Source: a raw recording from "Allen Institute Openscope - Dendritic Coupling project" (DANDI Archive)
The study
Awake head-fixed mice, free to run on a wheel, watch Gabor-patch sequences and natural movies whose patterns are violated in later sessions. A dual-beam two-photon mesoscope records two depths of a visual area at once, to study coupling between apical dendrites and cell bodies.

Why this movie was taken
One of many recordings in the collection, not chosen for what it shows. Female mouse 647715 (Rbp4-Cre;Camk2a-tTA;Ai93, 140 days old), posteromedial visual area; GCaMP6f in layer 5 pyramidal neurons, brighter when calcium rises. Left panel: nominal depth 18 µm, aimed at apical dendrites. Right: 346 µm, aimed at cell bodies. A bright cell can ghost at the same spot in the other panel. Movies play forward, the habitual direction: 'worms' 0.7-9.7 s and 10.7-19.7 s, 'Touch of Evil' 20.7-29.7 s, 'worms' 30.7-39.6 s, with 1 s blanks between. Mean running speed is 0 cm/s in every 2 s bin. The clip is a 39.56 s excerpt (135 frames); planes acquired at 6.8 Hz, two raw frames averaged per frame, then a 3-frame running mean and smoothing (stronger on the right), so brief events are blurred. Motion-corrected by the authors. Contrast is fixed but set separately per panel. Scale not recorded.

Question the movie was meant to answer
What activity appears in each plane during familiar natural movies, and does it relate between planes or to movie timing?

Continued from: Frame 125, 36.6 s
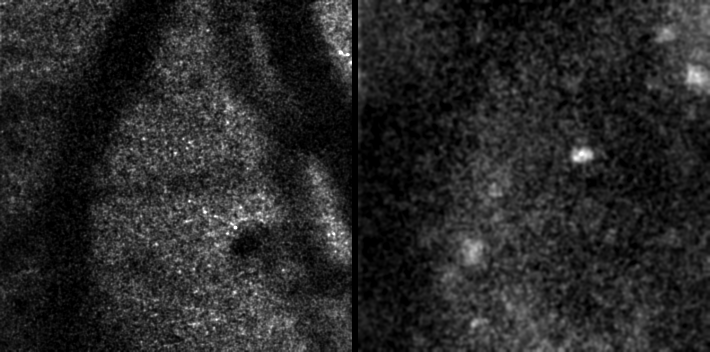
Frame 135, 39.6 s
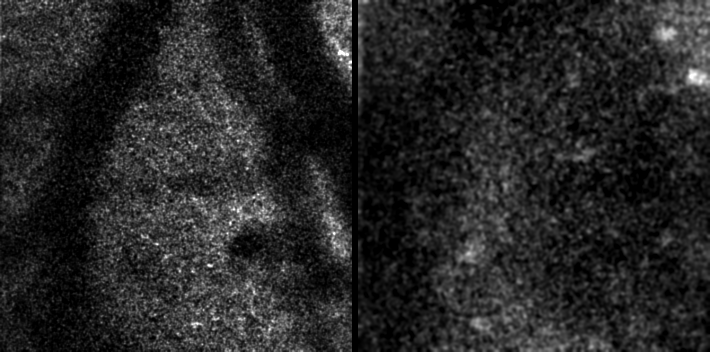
The layer 5 population ends the third 'worms' presentation with its last bursts fading and no shared burst. The mid-field soma dims from 36.6 to 37.2 s, probably as calcium clears after its peak. The deep image slips sideways at 37.2 and 37.8 s, which exaggerates that fall and probably explains why the edge pair weakens and is restored by 38.4 s; layer 1 does not move with it. The lower-left soma stays diffuse, consistent with its burst being over. In layer 1 most of the segments beside the vessel fade, while the vessel keeps its shape.

Low in layer 1, short segments and puncta, including the branch active at 23.6 and 29.2 s, strengthen weakly around 38.4 s, then mostly fade. Both planes brighten diffusely at that moment, so this may be a modest tuft event or part of a wider change. The mid-field soma brightens slightly at 38.4 s and shrinks to a faint streak by 39.6 s, a step too large to trust from one noisier final frame.

Across the excerpt, both planes show sparse, mostly staggered activity with occasional small groups; neither reliable movie locking nor dendrite–soma coupling is established.

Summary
Layer 5 pyramidal neurons collect input on basal dendrites and on apical tufts in layer 1. Dendritic or backpropagating spikes can link these compartments, and GCaMP6f reports the resulting calcium. Here activity was sparse and mostly staggered. Tuft branches brightened briefly near 0.6, 4.7, 15.1, 15.6, 23.6 and 28.6–29.2 s, each largely gone within about a second. Individual somata fired at other times, and several fired more than once: the mid-column cell at 7.7, about 17 and 23.9 s, the left-edge cell at 8.3 and 25.4 s, the left cell at 13.6 and 17.7 s, the upper edge cell at 12.1, 22.4 and 30 s, and the edge cell in strong bursts from 18.3 and 25.1 s. Small groups were coactive at 13.3–13.9 s, 23.9–24.2 s and 35.4–36.6 s. No recurrent depth shift was evident: the layer 1 vessel and texture stayed constant, while the deep image slipped sideways in isolated frames (clearest near 11.2, 20.7, 23.6, 27.8, 32.5, 37.2 and 37.8 s). The population ended without a shared burst.

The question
The movie answers this partly. It shows activity in both planes: branch events in layer 1 (0.6, 4.7, 15.1–15.6, 23.6 and 28.6–29.2 s) and somatic transients below (7.7, 13.9, 17.7, 18.3, 23.9, 25.4 and 36.0 s). The relation between planes is unresolved. The best coupling candidates are the mixed event at 23.6–23.9 s and a layer 1 punctum that flashed at 13.9, 17.7 and 36.0 s with bursts among the lower-left somata. However, the punctum accompanied different cells, shared input could explain both cases and no trunk is traced. Diffuse brightness also rose and fell together in the two planes, even over vessels, so it cannot be read as coupling. Movie locking is not supported. Tuft events followed the first two 'worms' onsets by 3.7 and 4.1 s, on different branches, but the third presentation lacked a clear match at 34.4–35.7 s. No cell's time course repeated reliably across the three 'worms' presentations, and no consistent onset or offset response appeared. Three repeats cannot exclude a weak relation.

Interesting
1. Tuft branches may act separately. The straight dendrite peaks at 15.1 s and other segments half a second later, with no clear rise in the cell bodies seen. This could be local dendritic spikes or simply different cells. In primary visual cortex, only 1.4% of layer 5 tuft events lacked a somatic event, while about 40% of somatic events faded before reaching the tuft (PMC6974354), so parent somata outside this plane or field are the likelier explanation. Confidence is low to moderate. Sparse labelling with traced branches and faster imaging would distinguish them.

2. Some neurons and branches are repeatedly active at different delays after clip onset. The edge cell bursts most strongly, and one short branch below the layer 1 vessel fires at 23.6, 26.6 and 28.6–29.2 s. They may be more excitable, follow internal state, or be a layer 5 subtype; for the edge cell, two overlapping cells are also possible. Confidence is moderate for repeated activity and low for cause. Longer recordings with pupil tracking, lower gain and projection-specific labels would help.

3. Somata in the deep plane seem to dim together in single frames, which could pass for shared silencing or brain movement. A displaced copy of the cells appears in the clearest of these frames while layer 1 stays still, so faulty alignment of the dim deep plane is the likelier cause. Confidence is fairly high for the sideways slip and moderate for its origin. A calcium-independent red marker or the unaligned recording would settle it.

